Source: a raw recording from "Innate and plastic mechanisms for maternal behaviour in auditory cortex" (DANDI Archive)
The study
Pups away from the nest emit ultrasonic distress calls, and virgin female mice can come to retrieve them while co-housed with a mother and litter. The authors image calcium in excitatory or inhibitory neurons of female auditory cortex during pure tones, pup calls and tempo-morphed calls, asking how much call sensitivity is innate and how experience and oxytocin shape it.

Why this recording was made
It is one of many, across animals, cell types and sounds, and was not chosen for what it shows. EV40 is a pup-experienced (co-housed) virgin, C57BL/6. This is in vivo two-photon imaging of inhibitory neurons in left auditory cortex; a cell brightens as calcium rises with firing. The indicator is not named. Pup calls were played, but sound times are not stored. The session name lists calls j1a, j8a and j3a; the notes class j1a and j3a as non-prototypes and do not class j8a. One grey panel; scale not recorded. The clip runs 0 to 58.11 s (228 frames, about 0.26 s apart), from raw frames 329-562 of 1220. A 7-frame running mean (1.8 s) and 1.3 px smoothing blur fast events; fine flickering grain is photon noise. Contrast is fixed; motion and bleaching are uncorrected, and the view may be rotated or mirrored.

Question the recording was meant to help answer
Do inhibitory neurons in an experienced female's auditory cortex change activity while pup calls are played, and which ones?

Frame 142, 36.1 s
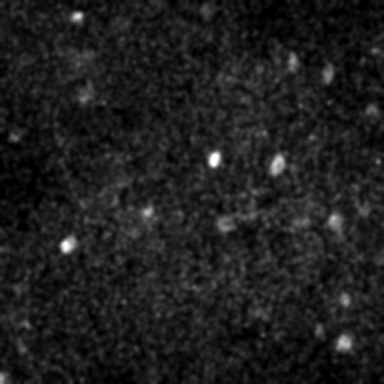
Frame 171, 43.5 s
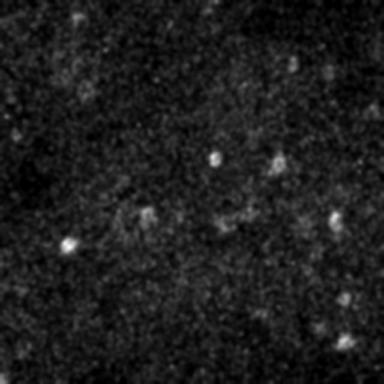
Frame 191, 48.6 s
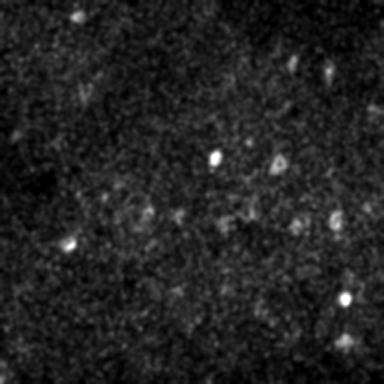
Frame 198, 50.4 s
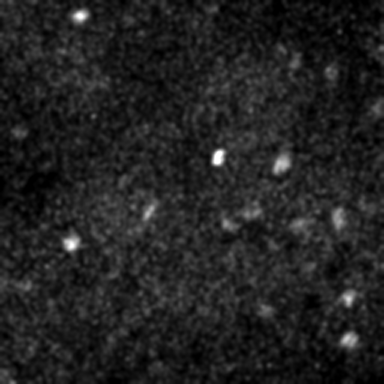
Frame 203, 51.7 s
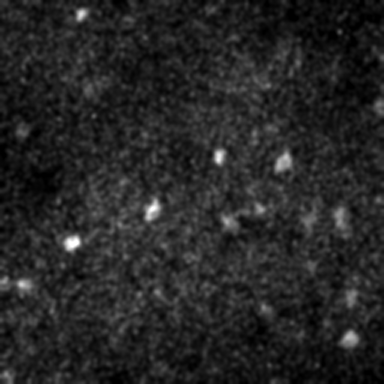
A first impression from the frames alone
One small interneuron gives an isolated, firing-like pulse that its nearest neighbour does not share. Seen: this soma brightens from about 40.4 s, is compact and bright at 41.5 s and is nearly back by 44 s. It stays in place, and the somata hardly slide sideways. The lower-right cell below it shows no matching pulse. Established: a spike burst lets calcium in, and its clearance gives a rise and fall over seconds, here slowed further by the 1.8 s averaging. Inference: a private burst is the simplest reading. The tapered neighbour's centre also changes in this window, so a local depth wobble is still possible.

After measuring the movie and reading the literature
One small inhibitory neuron briefly flashes alone
A single small inhibitory neuron in a mouse's auditory cortex brightens for about two seconds while no other detected cell does, but it flashes again at other times, and 37 of the 40 flashes counted in this movie are not shared with the nearest cell, so this is ordinary cell-by-cell activity.

What could not be tested comes first. There is no depth stack, second colour, unaveraged recording or sound log, so neither a depth shift nor a call response can be settled. An attempt to read depth from tissue texture failed its own control.

The brightening itself is real. With the display curve reversed and frames realigned, the small soma above the lower-right cell climbs from about 100 to 315 raw units and returns within about 3.5 s, some 16 times the noise of cell-free tissue. The gain stays inside the soma, which keeps its place, and no pixel saturates. None of the 24 other detected cells has an event within 1.5 s.

A calcium transient is the best reading, at about 83%. A model from motion and background, cross-validated, finds cells that brighten when the frame slides (R2 up to 0.80) but not this one (-0.19). Against it: the lower-right cell's outline changes unusually (97th percentile), four other cells dim and one brightens by 3.5 to 5.4 noise units in the same window, and rise and fall are symmetric. A small wobble may well coincide. It would have to nearly triple one soma while the cell below stays level, which makes it the weaker reading.

Averaging and excerpting matter. The 1.8 s running mean could not create the rise, which is confined to one soma and absent from 40 null regions, but it sets much of the 2 s width and symmetry, so the 'fast rise, slow decay' signature is not available. A single plane is blind to depth. The 58 s excerpt makes 'isolated' fragile, and even within it the cell has five events, one larger, at 49 s; it has four more in another recording of the same field.

Being private is not special. In this movie 16 of 25 cells have 40 upward events, 37 not shared with the nearest cell; random timing would give 36. Five other movies give 23/26, 56/71, 76/92, 46/55 and 5/5, near chance; the second movie of this field shows slightly more sharing than chance, and in three movies downward events are common, so those counts are coarse. The claim is limited to the detected bright cells of these six excerpts from five mice or fewer; they say nothing of experience or sound.

Seen: a soma-confined rise without a partner. Inferred: calcium entry. Untested: spikes, cause, call selectivity. The nearest paper opened, PMC9279161, already shows diverse activity among inhibitory cells imaged together; little is left as new. The source paper could not be opened.

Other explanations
Local depth wobble or tilt, about 12%. For: B's outline change at the 97th percentile, C9's at the 98th (2 of 15 cells); C13 falls 5.4, C2 4.4 and C4 3.7 null SD while C5 rises 3.9; rise and decay are symmetric, as a wobble would also give. Against: A's own outline change is at the 54th percentile; outlines of B and N do not predict A (R2 -0.35, -0.36); B's brightness hardly moves; somata of about 10 micrometres change little with a few micrometres of depth shift (stated in PMC7318612). Lateral sliding: under 2%. Field-wide or neuropil flash: under 2%. Photon noise: under 1%. Call-evoked versus spontaneous firing: both fit the calcium explanation and cannot be separated here.

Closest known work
Nearest opened: PMC9279161 (passages): simultaneous two-photon calcium traces of many identified inhibitory neurons in visual cortex, with diverse, subtype-organised spontaneous activity. Same: inhibitory cells in one field fluctuate differently. Differs: visual cortex, identified subtypes, no pup calls. What is left as new: nothing beyond one more example in auditory cortex. PMC5830453 (opened, passages): responses in sensory cortex can vary widely even between neighbours; auditory cortex and pup calls in mothers, but electrical recording of Fos-tagged cells. PMC4460767 (opened, passages): auditory-cortex VIP and PV cells fire spontaneously and to sound; single-cell recording under anaesthesia. PMC7318612 (opened, passages): depth-motion artefacts. PMC5630625 (opened): a synaptic result, not a match. PMC5066836: not openable.

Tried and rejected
My first event count (24 of 25 cells, 74 events, 63 private) is withdrawn: inverted traces gave 50 events because troughs between peaks counted. The strict count, excursions from the cell's median of at least 6 null SD, gives 40 upward and 5 downward events in 16 of 25 cells, and none in 40 cell-free regions. Of the 40, 37 are private; random time shifts give 36.0 (5-95%: 34-38), so privacy is what independence predicts. In rec_15980578, 23 of 26 are private against 25.2 expected (24-26), so a little sharing exists there. Lateral-shift lookup predicts 139-186 over the pulse and 180 at its 315 peak. Motion plus background, fitted outside the window, reaches about 200 in it and stays there, so at most part of the rise follows it. Local texture as depth proxy: pulse at the 51st percentile, but positive control failed, uninformative. Undoing the running mean: steps of +241 to +293 up and -243 to -343 down (noise SD 44), abrupt both ways, shape not resolved. Saturation: none in this pulse; the 49.2 s pulse clips up to 57 pixels. First alignment script failed on a software argument.

